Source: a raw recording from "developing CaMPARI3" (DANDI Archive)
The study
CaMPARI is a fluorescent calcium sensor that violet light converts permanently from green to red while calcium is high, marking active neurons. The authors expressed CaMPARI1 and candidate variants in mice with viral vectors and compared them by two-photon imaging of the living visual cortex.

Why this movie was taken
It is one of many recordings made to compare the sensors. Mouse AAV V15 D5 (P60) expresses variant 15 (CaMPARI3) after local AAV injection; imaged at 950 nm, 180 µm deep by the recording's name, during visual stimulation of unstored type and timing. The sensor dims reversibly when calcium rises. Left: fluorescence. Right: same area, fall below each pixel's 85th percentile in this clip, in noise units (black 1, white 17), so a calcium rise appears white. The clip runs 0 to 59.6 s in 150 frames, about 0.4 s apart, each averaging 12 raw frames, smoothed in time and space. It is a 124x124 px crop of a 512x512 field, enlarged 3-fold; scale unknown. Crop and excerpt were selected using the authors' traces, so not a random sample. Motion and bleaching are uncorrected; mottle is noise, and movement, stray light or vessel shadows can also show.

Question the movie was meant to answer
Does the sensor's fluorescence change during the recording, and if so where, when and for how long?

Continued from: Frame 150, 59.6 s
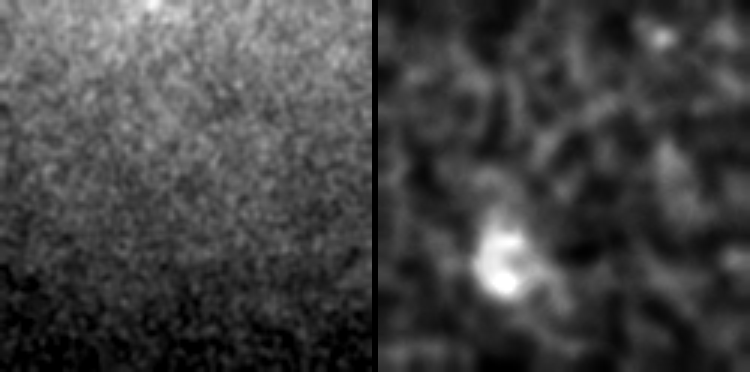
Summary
CaMPARI3 dims reversibly when calcium binds it, so a spiking neuron should darken, then brighten as pumps and exchangers clear calcium. One labelled neuron in visual cortex, with a bright ring of sensor around a darker centre that is probably the nucleus, did this repeatedly. It stayed bright until about 8 s, then dimmed almost to the level of the surrounding haze by 12.8 s and recovered by about 18.5 s. Weak, partly lopsided dimming followed near 23, 34, 42 and 54 s, costing the soma roughly a quarter to a third of its contrast each time. A second large response began at about 44 s, held half-dimmed until about 51 s and ended by 52.8 s. A third began at 56 s and was still near maximum at the clip's end.

The neuropil, probably labelled axons and dendrites, dimmed by about 3 to 11% across the field from about 8, 20, 32, 41 (deeper from 44), 53 (briefly) and 56 s. Firing is the likeliest cause of the large somatic responses, but focus changes could have contributed, and displacement probably distorts the weak ones.

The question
Yes, the sensor's fluorescence changes, most clearly in one soma: strongly at about 8–18, 44–52 and 56–59.6 s (unfinished), and weakly at 20–25, 32–37, 41–43 and 53–55 s. Weaker field-wide dimming accompanies all of these, and bright structures at the field's edges often dim too.

The movie answers where, when and for how long clearly for the first two large responses, but only partly for the rest. The soma is bright at 0.0 s, lost at 12.4 s and only weakly dimmed at 32.8 s; it shows a ring of loss at 48.8 s and strong loss at 59.6 s. Recovery in place rules out bleaching as the main cause, although the soma never regains more than about 80% of its best early contrast. The movie cannot prove calcium as the cause, because a focus shift could also hide the soma, nor link responses to stimuli of unknown timing.

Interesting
1. The soma and the neuropil start to dim together, within the time resolution; the soma then falls further and for longer. A shared input could drive both. But even the darkest tissue dims by a similar fraction, so movement, stray light or dilating blood vessels, which can lower two-photon fluorescence without calcium (PMC12119086), could cause the field-wide part. Confidence in the timing is fairly high, in the cause low. Recording stimulus, running and pupil size, with a calcium-insensitive fluorophore as control, would test this.

2. The soma's responses vary from slight to strong, and the soma recovers later than the neuropil after the first and second large responses. From about 48 to 51 s it stays dim while the tissue around it, and a bright structure at the field's edge, recover. It may fire in bursts of different length, or its larger volume may clear calcium more slowly. I am fairly sure of the pattern, unsure of the cause. Simultaneous patch recording and imaging would relate dimming to spike number.

3. In the large responses the loss largely reproduces the cell's resting ring and is poorly explained by sideways displacement, whereas in some weak ones displacement explains it as well or better. Dimming of sensor in the cytoplasm is therefore likelier for the large responses; a shift in depth is still possible. Confidence is moderate. Fast multi-plane imaging with motion correction and a structural label would decide.

